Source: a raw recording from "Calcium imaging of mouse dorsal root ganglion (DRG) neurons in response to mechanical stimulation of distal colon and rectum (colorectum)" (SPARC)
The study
The colorectum, spinal nerves and T12 to S1 DRGs were removed together and kept in Krebs solution at 32–34°C. The authors recorded DRG responses to mechanical and chemical stimulation of the attached colorectum, to characterise the chemosensitivity of its afferents and map where they lie.

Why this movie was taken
It is one of many recordings in a systematic survey, not chosen for what it shows. It is widefield imaging of the L2 ganglion of mouse 20200907 (saline group). VGLUT2 sensory neurons express GCaMP6f (brighter when calcium rises); only a small share of a ganglion's neurons serve the colon. The file name gives the stimulus as graded colorectal distension (15 to 60 mmHg); onset times are not recorded. Left: fluorescence, reduced in size. Right: the same field aligned, showing each spot's rise over baseline relative to its surroundings (black none, white 6%), lightly smoothed. The right panel hides field-wide changes; movement, focus shifts, debris or dust can light it up. One frame in 7 of 1225 was kept (175), so brief events can be missed. No time stamps (complete recordings of this series last about 30 to 35 s); scale unknown.

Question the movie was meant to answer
Do any neurons in this ganglion change their calcium signal during colorectal distension and, if so, which, where and when?

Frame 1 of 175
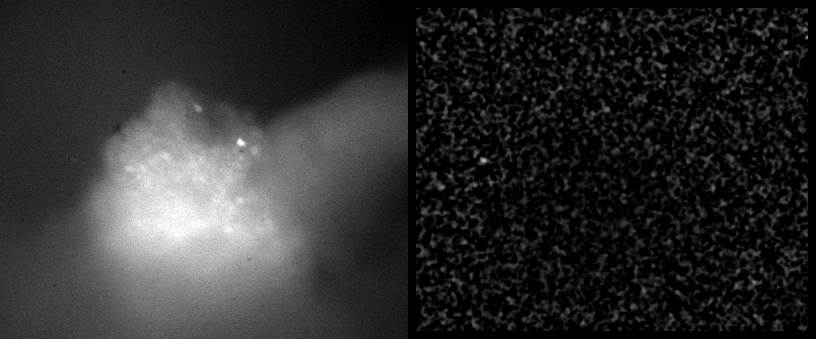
The L2 dorsal root ganglion houses cell bodies of sensory neurons, some of which probably send one branch to the colorectum and another to the spinal cord. When distension stretches the gut wall, mechanosensitive endings depolarise and fire. As spikes reach the soma, voltage-gated calcium channels open and GCaMP6f brightens; it then fades over roughly a second or more as calcium is cleared. Graded pressure can separate low-threshold afferents from those needing stronger, potentially noxious stretch. Because few L2 neurons serve the colon, a true response should be sparse: one or a few soma-sized spots rising while their neighbours stay steady.

At this point the ganglion shows no convincing response. VGLUT2-lineage somata appear as closely packed grains over a diffuse glow from deeper, out-of-focus cells, and a smooth, paler band leaving one side is probably nerve or root. One very bright body near that junction, and a fainter one at the ganglion's tip, could be neurons with high resting calcium or strong expression, damaged cells, or autofluorescent material; brightness alone does not show activity. The relative-rise map holds only scattered noise, and its brightest speck lies outside the ganglion, so it is unlikely to be a neuron. Whether distension has begun is unknown.

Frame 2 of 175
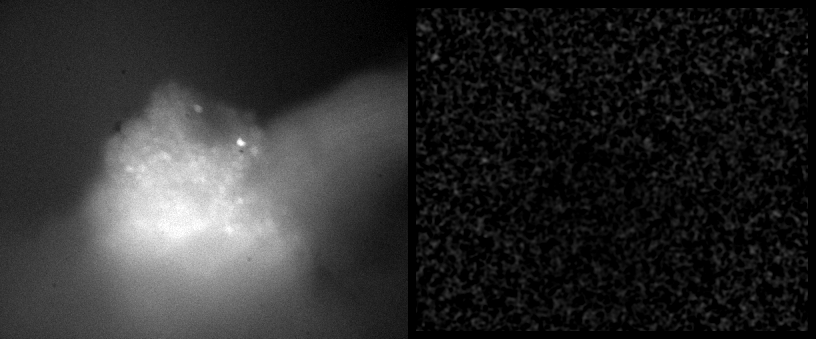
The L2 neurons remain at resting calcium: no soma rises above its neighbours, and the packed VGLUT2 cells keep the same pattern of brightness. The very bright body near the nerve junction and the fainter one at the tip are also steady and do not stand out in the relative-rise map, so nothing yet suggests that either is firing.

The speck outside the ganglion has almost vanished. If this recording has the usual length, only about 0.2 s has passed, faster than a somatic GCaMP6f transient would normally decay, which supports reading it as noise or debris. The remaining flicker is weaker and spread across tissue and empty bath alike, so it does not come from neurons.

Either distension has not started, or the pressure is still too low to recruit any colonic afferents whose somata are in focus here; one quiet interval cannot separate these.

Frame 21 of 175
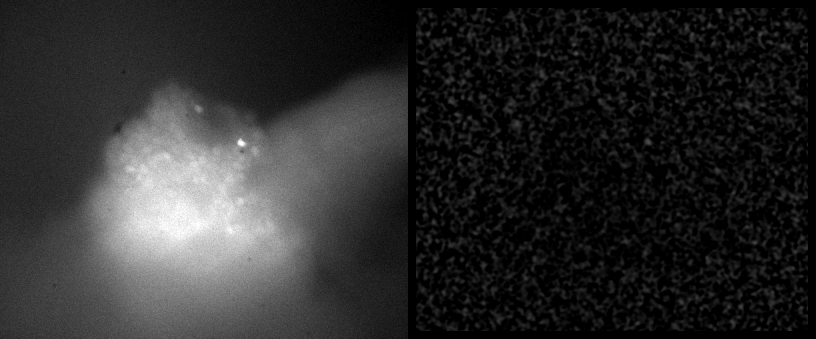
One L2 neuron may fire briefly near the start of this interval, which spans about 3 to 4 s if the recording has the usual length. A compact, soma-sized spot in the middle of the packed VGLUT2 somata jumps by about 2.5% over its surroundings at frame 6 and fades over the next three samples, under a second. A sharp rise with a slower fall is what one or a few spikes should leave in GCaMP6f fluorescence; in earlier work on colorectal afferents a single spike gave a rise of a little over 3% that recovered in 1 to 2 s (PMC6513768). The spot is only just above the noise, so it is a candidate. In another recording of this ganglion at a different focus, a weak rise appears at the same place at a similar sample, which makes chance less likely but does not rule out a recording-start artefact.

The whole ganglion then shifts slightly between frames 6 and 9, by less than a tenth of a soma's width, while dust on the optics stays still. The attached gut may have tugged on it as pressure rose, but one shift cannot show that. The spot appears just before the shift is under way and fades although the tissue stays shifted, so displacement alone explains it poorly.

The very bright body near the nerve junction also matches a faint speck, clearest as the tissue moves. A tiny displacement of such a sharp object leaves a false rise at its edge, so this is probably not calcium.

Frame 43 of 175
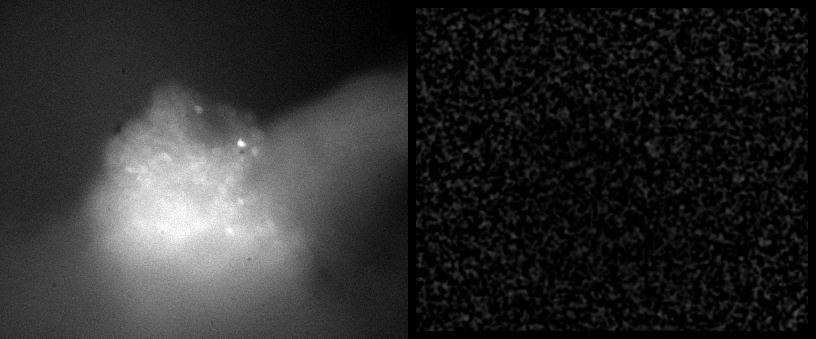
The L2 neurons show no clear calcium response, but the ganglion itself is being moved during this interval of about 4 s, assuming the usual recording length. It swings back toward its starting position around frame 31, stays about eight samples (roughly 1.5 s), then returns abruptly to the shifted side around frame 40. Each swing is a tenth of a soma's width or less, and the somata also blur slightly while the ganglion is back. The earlier stay on the shifted side lasted about 22 samples, or roughly 4 to 4.5 s. In earlier colorectal recordings each pressure step was held for 5 s (PMC6513768), so pressure going on and off in the attached gut is a plausible cause. A disturbance of the stage or perfusion could do the same.

No VGLUT2 soma rises with either swing, and the candidate from the last interval stays silent. If these are pressure steps, that soma does not fire at each one as a low-threshold stretch afferent would.

The very bright body near the nerve junction still coincides with a faint speck in the relative-rise map. Its outline moves with the rest of the ganglion, so displacement of a sharp object is the likely cause and no distinct calcium onset is seen.

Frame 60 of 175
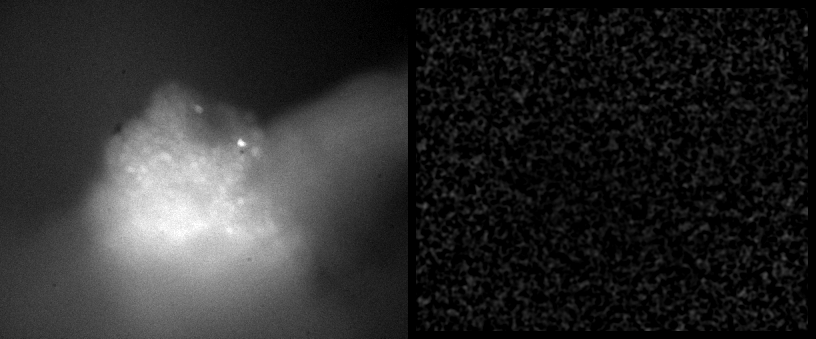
No L2 neuron is recruited over this interval, about 3 s if the recording has the usual length. The VGLUT2 somata keep their resting brightness pattern, and none shows the rise and slower decay that a burst of spikes should leave in GCaMP6f fluorescence. The flicker in the relative-rise map still changes place and covers the bath as well as the ganglion.

The ganglion stays on its shifted side throughout, with only slow creep. If that position means the gut is being held under pressure, no focused soma is firing strongly during the hold.

The very bright body near the nerve junction again matches a faint speck early in the interval, but this is lost in the flicker by the end. Fading of the speck as the tissue settles fits displacement of a sharp object better than calcium entry. Any colonic afferents could still be out of focus or too weakly active to detect.

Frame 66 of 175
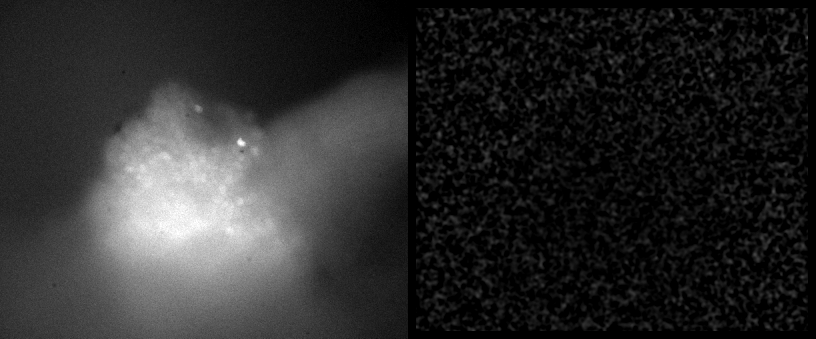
The L2 neurons remain at resting calcium for about another 1.2 s, if the recording has the usual length, although the ganglion is moved again. Around frames 64 to 66 it swings back toward its starting position and the somata blur slightly, after about 24 samples (4 to 5 s) on the shifted side. That repeats the earlier swing and makes a regular, imposed cause more likely, probably pressure being released in the attached colorectum.

No VGLUT2 soma brightens and then fades, and the relative rises are no stronger over the ganglion than over the bath. A strong response in a sharply focused soma is therefore unlikely; a single spike or a deep, blurred cell could still go undetected.

The very bright body near the nerve junction keeps its brightness and no longer matches a distinct speck in the relative-rise map, so there is no sign of sustained calcium entry there. Its identity remains unknown.

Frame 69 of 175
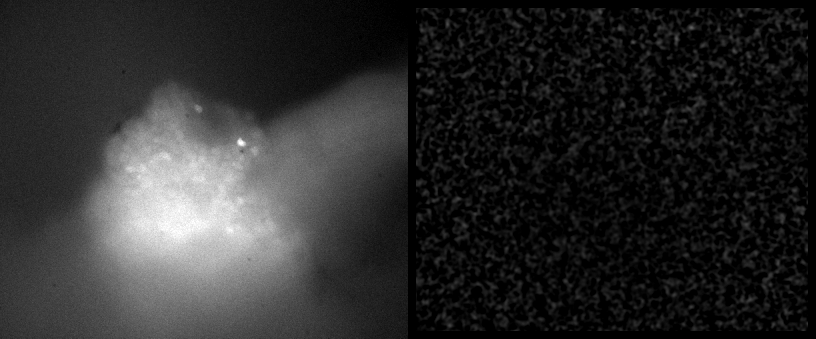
The L2 neurons show no detectable calcium response over about another 0.6 s, if the recording has the usual length. The VGLUT2 somata keep their resting pattern, no soma-sized spot rises and persists as it should after a burst of spikes, and the very bright body near the nerve junction is steady. The ganglion rests near its starting position after the last swing, without a further step.

In the latest sample, a faint, ragged patch of relative rise lies near the border between the ganglion, nerve and bath. It is barely above the flicker and more diffuse than a single soma. Flicker, or a tissue edge left slightly displaced by the recent swing, is a likelier cause than a neuron; a neuronal response would need a compact soma that stays lit in the next samples.

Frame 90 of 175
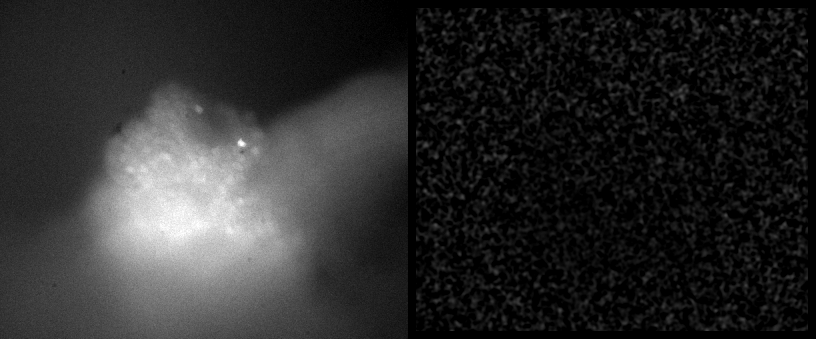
The L2 neurons remain at resting calcium for about another 4 s, assuming the usual recording length. No VGLUT2 soma rises and then fades as it should after a burst of spikes, and the very bright body near the nerve junction stays steady without a distinct speck in the relative-rise map.

The ganglion jumps back to its shifted side around frames 72 to 73, about eight samples after the last return, and then holds there. The cycle of a long stay and a short return is now clear: successive jumps to the shifted side are about 33 samples (6 s) apart. Repeated pressure steps in the gut, each held about 5 s, would explain this; the pressure itself is not recorded. The jump recruits no detectable soma.

The ragged patch noted last time at the border of ganglion, nerve and bath is gone, and a similarly faint cluster nearby lies over the bath, where there are no somata. Neither counts as firing. Weak firing or deep, blurred cells could still be missed.

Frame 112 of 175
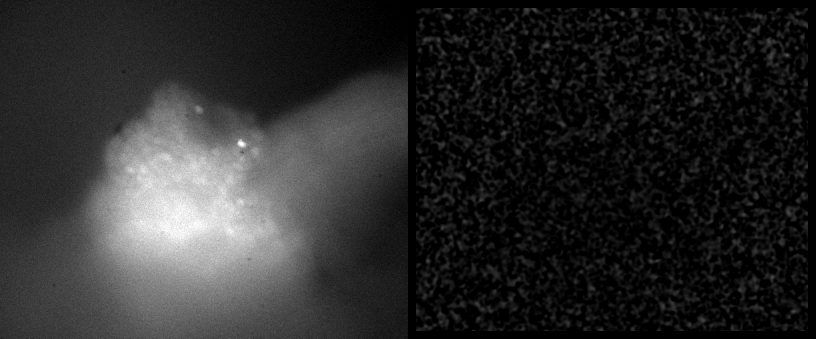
The L2 neurons stay at resting calcium for about another 4 s, if the recording has the usual length, through another full swing of the ganglion. The tissue returns toward its starting position around frames 97 to 98, stays about seven samples, and jumps to the shifted side again around frame 105. The timing matches the earlier cycles, which strengthens the idea of repeated pressure steps pulling on the attached tissue. If so, this would be the fourth step since the recording began, and probably the highest pressure so far.

No VGLUT2 soma brightens and then fades with either movement, and the very bright body near the nerve junction and the fainter one at the tip hold steady. Specks over the bath and near the ganglion's margin do not persist as calcium from a burst of spikes should.

The flicker is weaker over the brightest part of the ganglion than over the dim bath, as expected where more light is collected. A transient of about 3% or more in a focused soma there should stand out, but glow from deeper cells dilutes the relative rise, so weak firing could still be hidden.

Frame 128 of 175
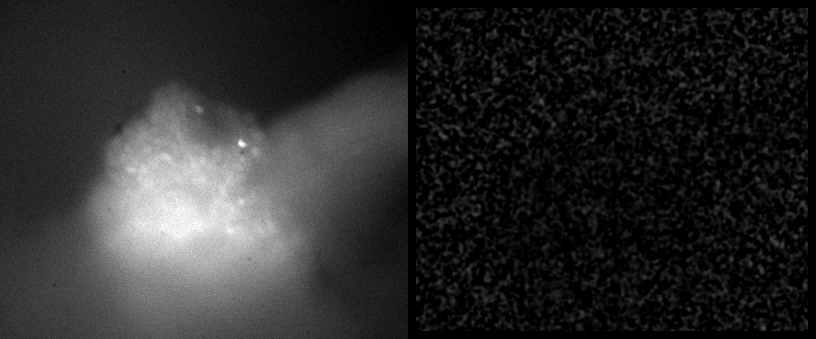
The L2 neurons show no detectable calcium response over roughly another 3 s, if the recording has the usual length. The VGLUT2 somata keep their resting pattern, the very bright body near the nerve junction and the fainter one at the tip hold steady, and no soma-sized rise outlasts the flicker. Specks beyond the tip and a faint cluster at the ganglion's upper margin are no stronger than the flicker, so they do not count as firing.

The ganglion is held on its shifted side throughout, about as far as at any time so far. If this marks the last and strongest pressure step, the absence of a lasting rise argues against a strongly driven, slowly adapting afferent among the focused somata. It does not exclude rapidly adapting ones: thoracolumbar colonic afferents, which run in the splanchnic nerves, are reported to adapt faster than pelvic ones and to include many with rapidly adapting mesenteric endings (PMC6288476). Weak firing and deep cells also remain possible.

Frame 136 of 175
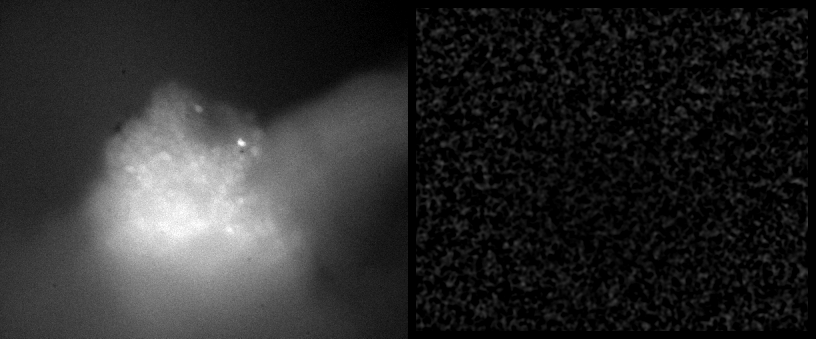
The L2 neurons remain at resting calcium for about another 1.5 s, if the recording has the usual length, while the ganglion swings back toward its starting position around frames 129 to 131. It had been on the shifted side for about 24 samples (4 to 5 s), like the earlier stays. If those stays were pressure steps, this release would end the fourth and last step named in the protocol, though the pressure is not recorded.

The VGLUT2 somata keep their brightness pattern, and none shows a clear rise followed by the slower decay expected after a burst of spikes. The nearest thing to a candidate is a faint, compact speck beside the very bright body near the nerve junction. It appears just as the tissue moves, barely exceeds the flicker and is then lost, so chance noise or displacement near that sharp, bright object is the likeliest cause.

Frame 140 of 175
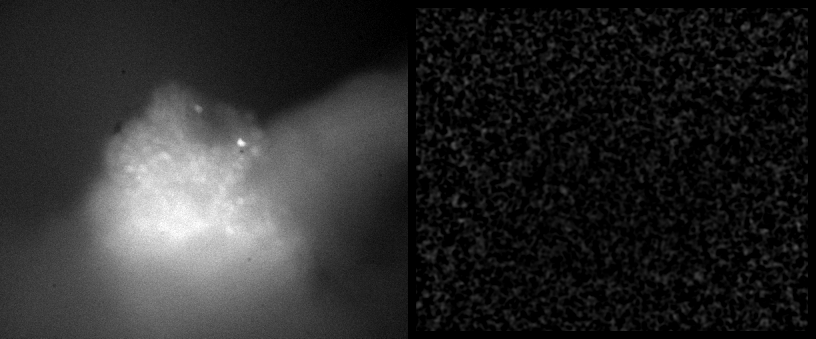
The L2 neurons show no clear calcium response over about another 0.8 s, if the recording has the usual length. The VGLUT2 somata keep their overall brightness pattern, and the very bright body near the nerve junction and the fainter one at the tip hold steady. The faint speck beside the bright body does not reappear, which favours noise or movement over calcium entry.

One compact, soma-sized speck in the middle of the granular part of the ganglion lasts through most of the interval, strongest around frames 138 to 140. It reaches only about 1% over its surroundings. About one spot in eight in the ganglion shows a rise this large by chance, so it cannot be read as firing, although its fixed position makes it worth watching. The ganglion rests near its starting position with only slow creep, so no abrupt movement explains the speck.

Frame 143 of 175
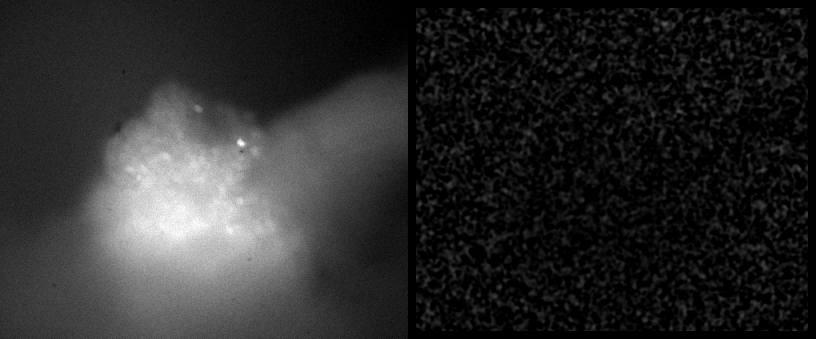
The L2 neurons remain at resting calcium for about another 0.6 s, if the recording has the usual length. The compact speck noted last time in the granular part of the ganglion fades by frame 142, so it was either noise or a very weak, brief rise.

The focused VGLUT2 somata keep their brightness pattern. The very bright body near the nerve junction and the fainter one at the tip are also steady, with no rise of their own.

Over four-fifths of the recording has passed, and the ganglion has made no further swing since frame 131. If the swings marked pressure steps, the gut is now probably unloaded. Weak firing or deep cells could still have been missed during them.

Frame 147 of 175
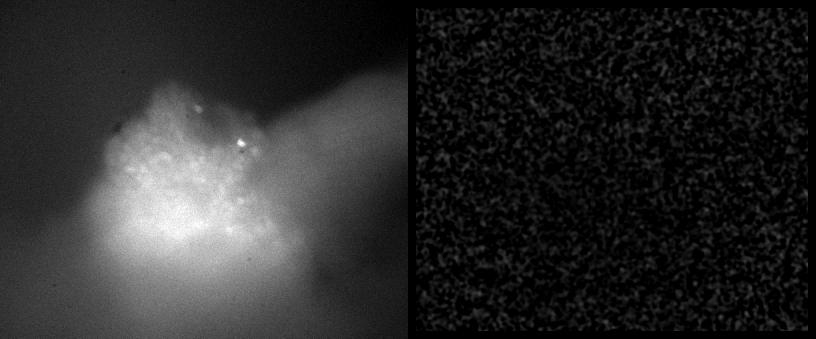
The L2 neurons show no detectable calcium response over about another 0.8 s, if the recording has the usual length. No VGLUT2 soma rises and stays raised from one sample to the next, and the very bright body near the nerve junction and the fainter one at the tip hold steady. The most noticeable flicker lies over the nerve and bath, away from the packed somata, and does not build.

The ganglion also stays in place and the somata remain as sharp as before. If the earlier swings marked pressure steps, this is a quiet period after the last one, with no detectable after-discharge in a focused afferent.

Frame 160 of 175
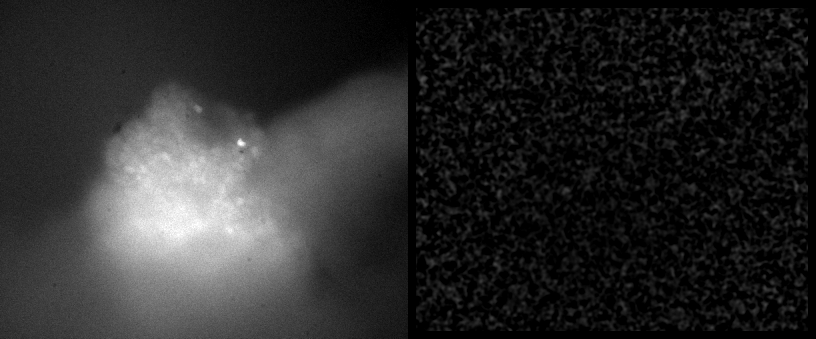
One L2 neuron probably raises its calcium here, the clearest event so far. A compact, soma-sized rise appears within the packed VGLUT2 somata, near the middle of the granular region, where the weak speck of frames 138 to 140 lay. It begins around frame 151 or 152, hangs at a low level, climbs to its peak at frames 157 and 158, and is falling by frame 160. The peak is about 2% over the surroundings, visible in the fluorescence itself once the soma is averaged, and clearly the strongest lasting rise in the ganglion. Glow from deeper cells probably dilutes it.

The climb takes about 1 s or more, if the recording has the usual length, which is slower than a single spike would give. Several spikes adding up, or a slower calcium rise, would fit better. The ganglion does not shift during it and neighbouring somata do not light up, so movement or focus is an unlikely cause.

The event starts roughly 4 s after the ganglion's last swing. If the swings marked pressure steps, this neuron fired after the last release rather than during stretch. Spontaneous activity is then at least as likely as a response to the gut, and the pressure record is missing.

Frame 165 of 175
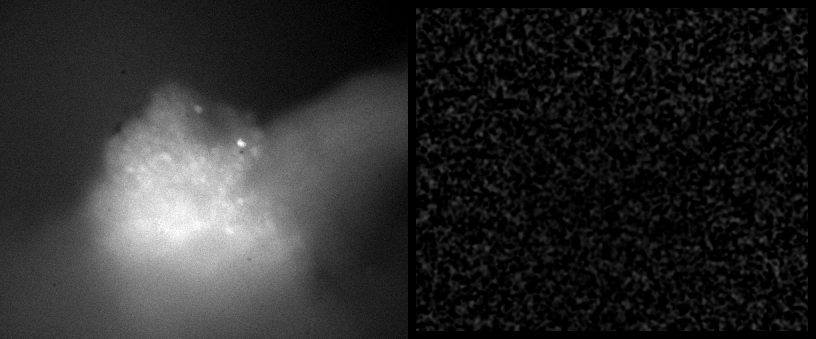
The L2 neuron in the middle of the granular region returns to resting calcium. Its signal is back among the flicker by about frame 162 and does not rise again over the rest of this interval of about 1 s, if the recording has the usual length. The fall from peak took about 1 s, which fits calcium clearance after a short group of spikes and not steady firing. In earlier work, GCaMP6f in DRG somata recovered within 1 to 2 s (PMC6513768). The very bright body by the nerve junction stays steady.

A faint, diffuse patch lingers for a few samples at the nerve-bath border beside the junction, clearest at frame 162 and lost by frame 165. It is too ragged for a soma and barely exceeds the noise. The ganglion makes no abrupt movement at that time, so the patch is probably flicker at the tissue edge.

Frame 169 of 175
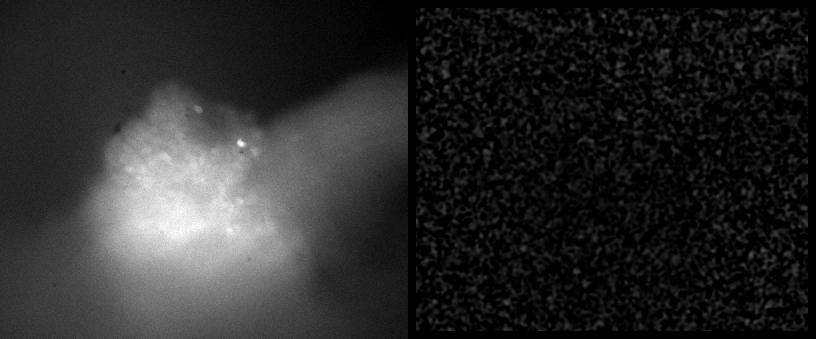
The L2 neurons stay at resting calcium for about another 0.8 s, if the recording has the usual length. The soma that rose in the middle of the granular region does not rise again, no other VGLUT2 soma lights up and persists, and the very bright body by the nerve junction is steady. The diffuse patch at the nerve-bath border does not return either.

The ganglion creeps slightly, without the abrupt swings seen earlier, and nothing ties this slow creep to the gut.

With about 1 s left, that soma has shown one clear rise. An afferent driven by held or stepwise increasing pressure would probably have fired during the earlier swings, if those marked pressure steps. A spontaneous burst, or a late response that follows release, fits the timing better.

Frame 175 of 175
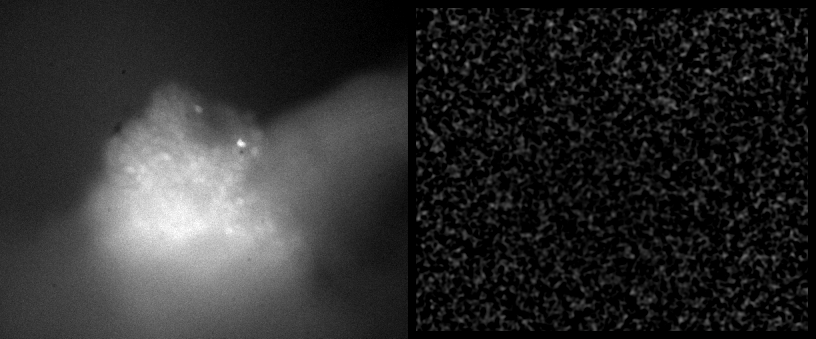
The L2 neurons end the recording at resting calcium. Over the last second or so, if it has the usual length, no VGLUT2 soma rises and persists, the soma that rose earlier stays silent, and the very bright body by the nerve junction is steady. In the final sample the flicker strengthens at once over bath, nerve and ganglion alike, as in the first sample; neurons could not cause that in empty bath, and less smoothing at the ends of the recording probably does.

Overall, two somata are candidates. One in the middle of the granular region rose by about 2% between frames 151 and 161, which is probably real; another nearby gave a brief rise at frames 6 to 9. The ganglion's abrupt, regular swings up to frame 131 suggest that the gut was being stepped through its pressures, and neither soma rose again and again with them. No neuron can therefore be called distension-sensitive with confidence. Strong, sustained recruitment of a focused soma is unlikely to have been missed; weak firing and deep afferents remain possible. Repeating the distension with the pressure recorded would be the useful test.

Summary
The L2 ganglion houses sensory somata, a few of which probably serve the colon. Gut stretch should make their endings fire; spikes reaching the soma open calcium channels, and GCaMP6f brightens and then fades over 1 to 2 s (PMC6513768). Times here assume a recording of 30 to 35 s.

Most VGLUT2 somata stayed at resting calcium throughout. One soma in the middle of the granular region gave a brief rise of about 2.5% at frames 6 to 9 (about 1 s in), just above the noise. A second soma nearby, also in the granular region, rose from about frame 151, peaked at about 2% over its surroundings at frames 157 to 158 (27 to 32 s) and was back to rest by about frame 162. This is the clearest event and can be measured in the fluorescence itself. The very bright body near the nerve junction held steady; its faint specks fit slight movement.

The ganglion also moved in abrupt swings of a tenth of a soma's width or less. It sat on a shifted side during four stays of about 22 to 25 samples (4 to 5 s), starting near frames 8, 40, 73 and 105, with returns of seven to nine samples between them and a final return near frame 130. Dust on the optics did not move. The pattern resembles four held pressure steps, as in this kind of protocol (5 s each in PMC6513768), but the pressure itself is not recorded.

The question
The movie does not establish that any L2 neuron responds to distension. Two somata are candidates for a calcium change. The stronger one rose at frames 151 to 161, about 4 s after the last swing, so if the swings mark pressure steps it fired after release, not during stretch; spontaneous firing is at least as likely. The weaker one rose at frames 6 to 9, as the first swing began, but not at the later swings, whereas a low-threshold stretch afferent should fire at every pressure. No soma rose consistently with the starts or ends of the swings, and none stayed raised during the shifted stays, for example at frames 60, 90 and 128. A transient of 3% or more in a focused soma should have been seen; weaker, deeper or very brief responses could be missed. Without a pressure record, quiet cells cannot be called insensitive. A sparse result is expected: colonic somata lie mainly in T13 to L1 and L5 to S1 (PMC6513768), so L2 is at the edge of that supply.

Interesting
1. The ganglion's swings may mark the stimulus. Gut pressure could pull on the attached nerves; a stage or perfusion disturbance could also do it. I am sure of the movement and its rhythm, moderately confident that pressure causes it. Another recording of this ganglion, also labelled distension, moved once out and back, without this rhythm, which is a reason for caution. Test: record pressure with the images and repeat with the gut disconnected.

2. The early soma may have fired in two recordings. In that other recording, focused at a different depth, a weak rise occurs at the same place at frames 7 to 10. Chance alone rarely gives such a match, but there the rise came well before any movement, so switching on the light or another start-up effect is possible. I am unsure it is a gut response. Test: start the recording several seconds before the stimulus and vary the delay.

3. The focused somata show almost no spontaneous activity. Few DRG neurons fire at rest elsewhere (about 3% in vitro and 4% in anaesthetised mice, PMC6625980), but weak firing may be hidden by glow, or cells may be unhealthy. I am moderately sure strong activity is absent. Test: high potassium or nerve stimulation for viability, with confocal imaging to detect weak events.

